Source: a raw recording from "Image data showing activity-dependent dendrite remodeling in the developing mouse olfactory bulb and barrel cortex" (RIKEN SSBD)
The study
The collection includes two-photon calcium imaging of the mouse olfactory bulb in the first postnatal week, when mitral cells prune their primary dendrites to a single glomerulus. Other recordings cover other ages, living pups, sensory axons and odour trials.

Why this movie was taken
It is one of the unstimulated recordings, from an acute slice of a postnatal day 6 bulb perfused with artificial cerebrospinal fluid. Mitral/tufted cells, whose dendritic tufts fill the glomeruli, express the calcium sensor GCaMP3. No stimulus or drug is recorded. Left: fluorescence in grey, lightly smoothed, fixed contrast. Right: dF/F of the same field, black (0 or less) through purple and orange to pale yellow (0.6 or more), relative to a running 120 s median, so sustained changes may be muted; blurred by 4 µm, no background subtraction. Single plane, 509 x 509 µm. 600 frames 0.430 s apart, 0 to 258 s of a 301 s file, itself an excerpt of a longer recording. Age, indicator, pixel size and interval are inferred. Motion and bleaching are uncorrected: movement or focus drift can alter both panels, and fine speckle is noise. Dendrite remodeling cannot be seen on this timescale.

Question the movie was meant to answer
Without a recorded stimulus, does calcium signal in mitral/tufted cells change over time at this age, and if so where, when and how is it shared across the field?

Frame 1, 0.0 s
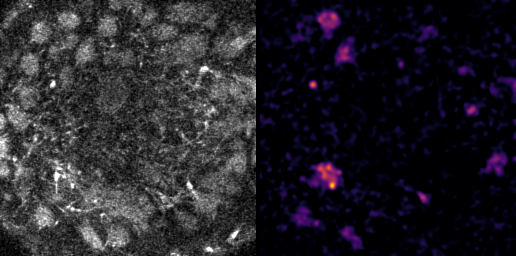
Mitral and tufted cells are the bulb's output neurons. Each mature mitral cell sends one primary dendrite into a glomerulus, where its tuft receives olfactory nerve glutamate and shares excitation with sister tufts through dendritic glutamate release and gap junctions. Pruning of surplus dendrites is nearly finished at P6, when about four in five mitral cells already reach a single glomerulus (PMC10644373), and activity generated within the bulb is thought to influence which dendrites survive (PMC11873734). Slicing cuts the axons off from the nose, though severed terminals may still release transmitter, so this unstimulated recording asks whether the bulb generates calcium activity by itself and which compartments share it.

GCaMP3 fills rounded patches roughly 40 µm across around the margin, probably glomerular tufts. Fine processes and a few compact bright bodies, probably somata or thick dendrites, lie between them and a dim centre.

The network is already unevenly active. Calcium is above its running baseline in two upper patches, a branched cluster at lower left with one intense spot, a compact body beside the upper patches, and weaker sites toward the right. Many equally fluorescent patches stay near baseline, so resting brightness does not predict activity, and elevation is compartment by compartment rather than field-wide. One frame cannot show whether these signals are rising or decaying, or whether they are linked.

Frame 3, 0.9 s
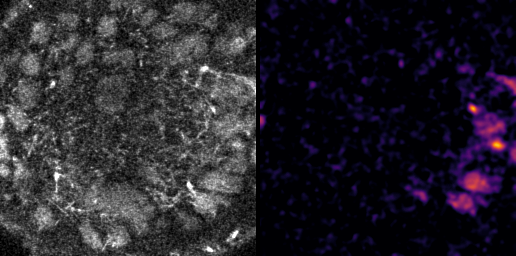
The slice generates its own calcium activity, and within a second that activity passes from one group of mitral/tufted compartments to another. The two upper patches and the lower-left cluster, elevated at the start, are already fading at 0.4 s and near baseline by 0.9 s, so the first frame probably caught them late in decay. Meanwhile the right margin is recruited. A compact body there strengthens by 0.4 s as two neighbouring lower-right tufts and a strand at the edge rise; by 0.9 s another tuft and an intense spot light up in the gap between them. Recruitment is therefore patchy and does not sweep steadily from one end.

Neighbours rising within about half a second suggests shared drive, perhaps glutamate spillover or excitatory interneurons linking glomeruli, though independent bursts could coincide. Opposite changes across a stationary field argue against focus drift. A full decay within a second is plausible for this sensor, since calmodulin-based indicators of its generation decay at about 1 to 5 per second (PMC4630588), so firing probably stopped abruptly and the frames follow calcium clearance fairly closely.

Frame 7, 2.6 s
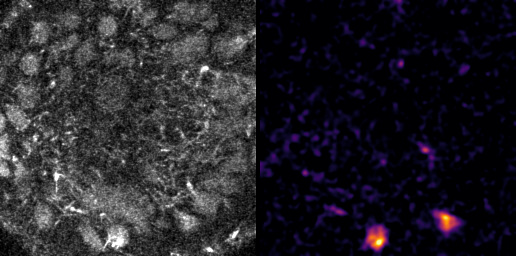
Activity moves on again, leaving the right margin and reaching the bottom edge through separate tufts rather than a continuous front. The right-hand tufts fade almost to baseline by 1.7 s, while a compartment at the edge outlasts them to 2.2 s. As they decline, a patch on their inner side peaks at 1.3 s and subsides within about a second, alongside a weak, brief rise in an upper-right tuft. Two bottom tufts about 140 µm apart then begin faintly together at 2.2 s and are strong by 2.6 s, with the tissue between them and the large neighbouring tuft near baseline.

Each bottom tuft is active over much of its extent, suggesting that sister dendrites there are recruited together, probably by shared glutamate and gap junctions. Their matched onset hints at common input: interglomerular excitation, or perhaps immature mitral cells still reaching two glomeruli. One coincidence cannot distinguish these from chance.

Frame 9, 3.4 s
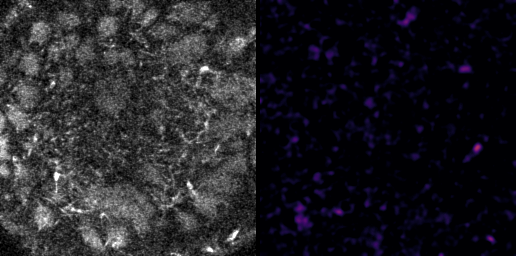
The paired burst ends as it began, with both bottom tufts losing calcium in step: strong at 2.6 s, clearly weaker at 3.0 s and near baseline by 3.4 s. Calcium influx has probably stopped in both, leaving pumps and exchangers to clear the ion. The matched fall adds little to the case for common input, since similar clearance and GCaMP3 unbinding would make any two tufts decay alike.

No comparably strong group takes over, so the network drops into a relative lull. A small patch beside the right-hand tuft of the pair appears only at 3.0 s, too briefly to establish that the burst spread. A lower-left tuft rises weakly and stays slightly raised. Near the right margin, a compact body, probably a soma or thick dendrite, strengthens from 3.0 to 3.4 s with a short tail, while the tufts around it stay quiet. That suggests single cells can be active without their neighbourhood, although their own tufts may lie outside this plane.

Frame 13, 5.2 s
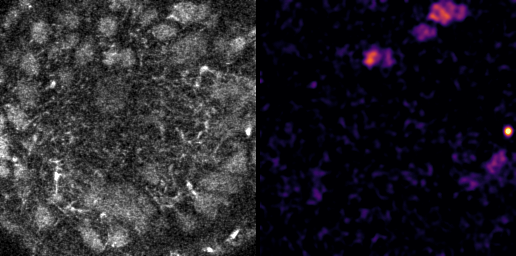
The lull ends with another widely shared burst, covering about as much tissue as the one at 0.9 s but at the top of the field, as several glomerular tufts are recruited within about a second. One upper-central tuft leads at 4.3 s, with two upper-right tufts, some 120 and 170 µm away, rising weakly. By 4.7 s all three are strong, and the leader's two flanking neighbours have joined unequally. The left one is back near baseline by 5.2 s, while the right one stays weak but active as the leader declines. These differences follow tuft boundaries, so each glomerulus probably sets its own burst strength and duration, even if onset is shared. Interglomerular excitation could supply that timing, but intervening tissue stays quiet and no wavefront is visible.

A compact body at the right margin lights abruptly at 4.7 s, and two tufts below it begin rising at 5.2 s. It may be a cell or dendrite linked to them, but one sequence cannot prove it drives them. The earlier tailed body decays by 4.3 s without recruiting nearby tufts.

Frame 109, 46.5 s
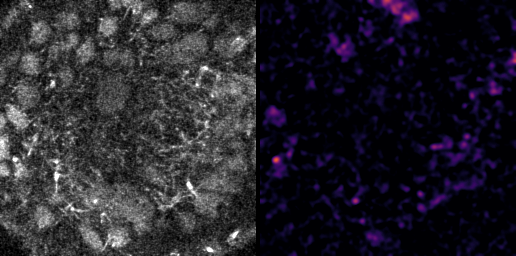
About 40 s on, the slice is still generating patchy bursts, so the activity is ongoing rather than a transient confined to the start. Glomeruli reached much stronger calcium in between: the left bottom tuft saturates at 10.8 s together with an adjacent tuft and branched processes, and an upper tuft saturates at 22.0 s. Mitral/tufted groupings change from burst to burst.

The two bottom tufts now mostly fire apart. The right one is strong at 43.9 s and fading by 44.8 s as the left begins rising; the left saturates at 45.7 s and largely clears by 46.5 s. Since 5 s the left has burst about seven times and the right four, at varying intervals from each other, so the early paired burst was probably a coincidence rather than fixed common input.

Compartments also differ in duration. A branched cluster inside the right-hand tufts, probably thick dendrites or somata, stays raised from 43.9 to 45.7 s, suggesting prolonged firing. Two compact bodies nearer the right margin peak in turn, at about 42.2 and 43.1 s, without clearly recruiting neighbouring tufts.

Upper tufts remain active at 46.5 s. Faint signals along lower-right processes are probably dendritic calcium, because the field shows no measurable shift or loss of focus since 5.2 s.

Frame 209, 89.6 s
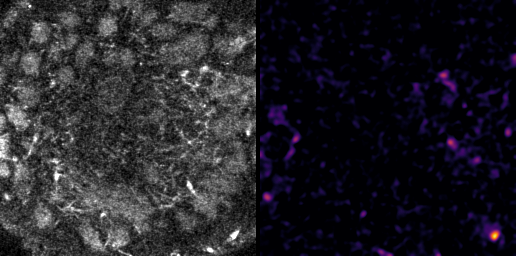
The slice now produces its largest regional burst, at 47.4 s, when glomeruli and processes along some 280 µm of the right margin fill with calcium together, one lower-right tuft saturating. It begins at 47.0 s and has mostly cleared by 48.2 s, about 5% of the field being active at the peak. The large lower patch fills at 49.5 s and again at 50.8 s, with upper tufts joining the second time. Neighbouring glomeruli probably excite each other here, but the rest of the bulb is not captured.

Another distributed burst comes near 88 s and recruits scattered compartments in sequence. The right bottom tuft is active from 83.6 to 84.9 s, tufts along the left margin at 85.3 s and the large patch in the dim centre at 85.7 s. After near-silence at 87.0 s, the left bottom tuft saturates at 87.9 s while the right is only weakly raised. The left had also risen weakly at 85.3 s, so the two tufts again show no fixed pairing.

Branched processes beside the saturated tuft rise with it and stay raised at 88.3 s as it fades, probably because firing also brought calcium into dendrites of the same or connected cells. An upper-left tuft and a tailed body near the upper right peak at 88.3 s, then a curved process on the right at 88.7 s. By 89.6 s mostly small sites remain active, including a compact lower-right body.

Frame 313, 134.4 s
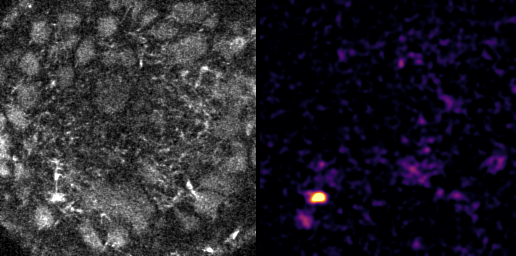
The bulb keeps producing chains of bursts in which adjacent glomerular tufts fire in succession. Near 98 s a left-margin tuft saturates, the dim-centre patch follows 0.4 s later, and lower-right tufts peak by 99.9 s, then the strand at the right edge at 100.4 s. From about 129 s a lower-right tuft rises at 129.2 s, the one below it at 129.7 s and a third at 131.0 s, while the edge strand brightens before broad upper-right tufts and branched processes fill at 131.0 s. Upper-left margin tufts peak in turn between 130.5 and 131.8 s, and two neighbouring top tufts at 133.1 and 133.5 s. Such local hand-offs fit glutamate spillover or short-range excitatory interneurons, but the order along the left margin is imperfect and later sites are distant, so this is no single wave.

The left bottom tuft saturates at 127.9 s, and the tuft directly beside it peaks at 128.8 s as it clears, another neighbour hand-off. The left tuft fires strongly again from 132.7 to 133.1 s. This time the right bottom tuft rises with it, at about half the strength, though it was silent five seconds earlier. Joint firing of these two thus happens only occasionally.

A compact lower-left body, probably a soma or thick dendrite, stays strongly active from 133.5 to 134.4 s as most tufts clear.

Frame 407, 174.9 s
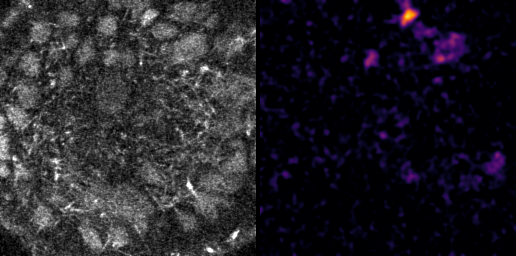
The edge site at the right margin gives its strongest burst of the interval at 150.3 to 151.6 s, saturating with its adjoining tuft while the tufts lower on the same margin fall quiet, so one margin compartment can fire hard without recruiting its whole region. A patch further inward rises about 2 s later, at 152.5 s.

By about 171 s neighbouring glomeruli along some 280 µm of the right margin fire as a group, more weakly than near 47 s. The lower tufts lead, one rising from 170.2 s and the rest by 170.6 to 171.0 s, and the intense edge strand joins only at 171.0 s and outlasts them at 171.4 s. The overlap favours shared local drive, probably glutamate spillover or excitatory interneurons, and the lower-to-upper order would also fit a fast, short-range spread. The left bottom tuft rises at 171.0 s too, outside this region.

The large lower patch then fills with calcium at 171.9 to 172.3 s and has mostly cleared by 172.7 s.

Compact bodies, probably somata or thick dendrites, fire without their surrounding tufts. Two at the lower-right corner peak in turn, and several widely separated sites are active at 173.1 s and fade by 174.0 s. Activity then returns to upper tufts by 174.9 s. The lower-left body has dimmed since 134.4 s, consistent with its earlier brightness being largely a calcium response.

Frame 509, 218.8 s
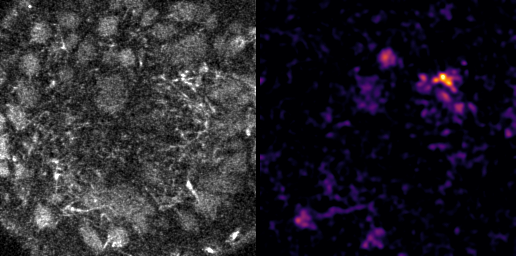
By about 216 s another distributed burst starts after a near-silent spell. It follows other regional bursts, with the right margin and large lower patch active together near 185 s and the right and left margins firing within half a second near 211.5 s. The right bottom tuft peaks at 215.8 s. Several small bodies or cut dendrites on the left flare together at 216.2 s and fade by 217.1 s, so a local group was probably co-driven. At the right margin the edge strand and adjoining tuft rise at 216.2 s, the strand intensifies at 217.1 s, and branched processes further inward are strong at 218.8 s as the margin clears. These inner branches need not be driven from the edge: the strand has burst some 40 times by now, and over that record their activity shows no consistent lag to it.

The large dim-centre patch and a small neighbouring tuft are active by 218.0 s. The left bottom tuft rises at 218.4 s, and a lower-left tuft at 218.8 s. A faint process about 100 µm long brightens between them. It probably carries dendritic calcium from cells serving the left bottom tuft, since it begins brightening with that tuft, before the lower-left one rises, and also rose with it in strong earlier bursts such as 10.8 and 87.9 s.

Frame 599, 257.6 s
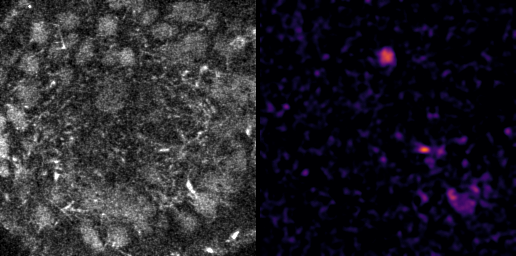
Late in the recording the slice is still bursting vigorously, and individual glomeruli can burst again within seconds. The large dim-centre patch fills with calcium at 252.0 to 252.4 s, clears by 253.3 s, then refills at 256.7 s with different partners, so its excitability recovers within about 4 s.

Along the bottom, the left tuft peaks at 255.0 s, the tuft directly beside it at 255.9 s and the right bottom tuft at 256.3 s, having also fired at 253.3 s. The step between the two adjacent tufts repeats the hand-off near 128 s, so these neighbours probably excite each other over a short range. The right tuft, some 140 µm away, has no steady order with the left: it led near 44 s and follows here.

At the right margin, a lower-right tuft rises first, at 253.7 s, and the edge strand peaks at 254.6 s. A curved inner process follows at 255.9 to 256.7 s, then a compact spot near its inner end at 257.6 s. The gaps of one to three seconds are far too slow for spike back-propagation, and with the edge bursting every five to six seconds such an order may arise by chance. A lower-right tuft fires strongly from 256.7 to 257.2 s, the brightest glomerular event as the sequence closes.

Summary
Mitral/tufted cells in this unstimulated P6 slice generated recurring calcium bursts throughout the 258 s, so activity can arise without the nose. Bursts filled individual glomerular tufts and typically lasted about 1 s at half height, probably because sister dendrites share glutamate and gap-junction coupling. Groupings kept changing: two bottom tufts burst together at 2.6 s and several upper tufts at 4.7 s, and distributed bursts followed near 88, 99, 129, 185 and 211 to 216 s, separated by lulls such as 87.0 s. The largest regional event was at 47.4 s, when some 280 µm of the right margin fired together; a weaker one near 171 s covered the same stretch. Compact bodies, probably somata or thick dendrites, sometimes fired while nearby tufts stayed quiet, and a long lower-left process repeatedly brightened with the left bottom tuft. A right-edge site burst again and again, most strongly near 151 s, and bursting had not run down by the end.

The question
Yes: calcium signal changes without a recorded stimulus, and the movie shows when, where and largely how it is shared. Activity is a glomerular patchwork. Mean correlation between active sites is about 0.36 within 40 µm and 0.17 at 40 to 70 µm, and indistinguishable from time-shifted data beyond about 150 µm. At most 16% of active sites were on in the same frame, and about 5% of the field was active at the largest burst, with no field-wide event or steady wave. The companion P2 slice, measured the same way, had up to 48% of sites on together and correlation still near 0.18 beyond 300 µm. One slice per age cannot prove a developmental change, but the contrast agrees with reports that waves at P1–2 give way to glomerulus-specific patterns from P3 (PMC11873734). The field moved by less than about 0.2 µm, so motion does not explain the bursts, and no repeated frames were found, so the steps shown follow the quoted interval if that inferred interval is right. The mechanism is not answered: nothing was blocked here, although in other work such activity depended on dendrodendritic glutamate release (PMC11873734). The running baseline could still hide sustained changes.

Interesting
1. The right-edge site bursts about every 5.6 s, some 45 times, with varying amplitude. Its rhythm is loose but real, with a second peak in its autocorrelation, and it fires together with its adjoining tuft (r about 0.7). This is far slower than external tufted cell bursting, about 2.5 per second in slices, and closer to the slow depolarizations of mitral cells, about 0.3 per second or less (PMC5776129), so a network rhythm is likelier than a single external tufted pacemaker. Confidence is moderate. Test with patch recording and glutamate or mGluR blockers.

2. The right margin has a preferred order, and it may alternate with the top of the field. A large lower-right tuft tends to fire about 0.4 s before the edge site (r 0.42, in both halves of the record), whereas the inner branches active at 218.8 s show no steady relation to it, so an outside-to-inside route is not supported. One upper tuft fires about 3 s after the edge (r 0.34, in both halves). Local spread and regional alternation through inhibition could explain this; confidence is moderate for the order and low for the alternation. Test with faster imaging, focal stimulation and partial GABA-A block.

3. Distance sets coupling among the bottom tufts. The left tuft and the one directly beside it are linked, the neighbour about 0.4 s later (r 0.39). The left and right tufts, 140 µm apart, are not (r near zero over the whole record, about 42 and 33 bursts), despite joint bursts at 2.6 and 133 s, so those were probably coincidences. Confidence is fairly high for the difference and low for its cause, which could be spillover or cells reaching both adjacent glomeruli. Test with single-cell dye fills, glutamate or gap-junction block, and older slices.

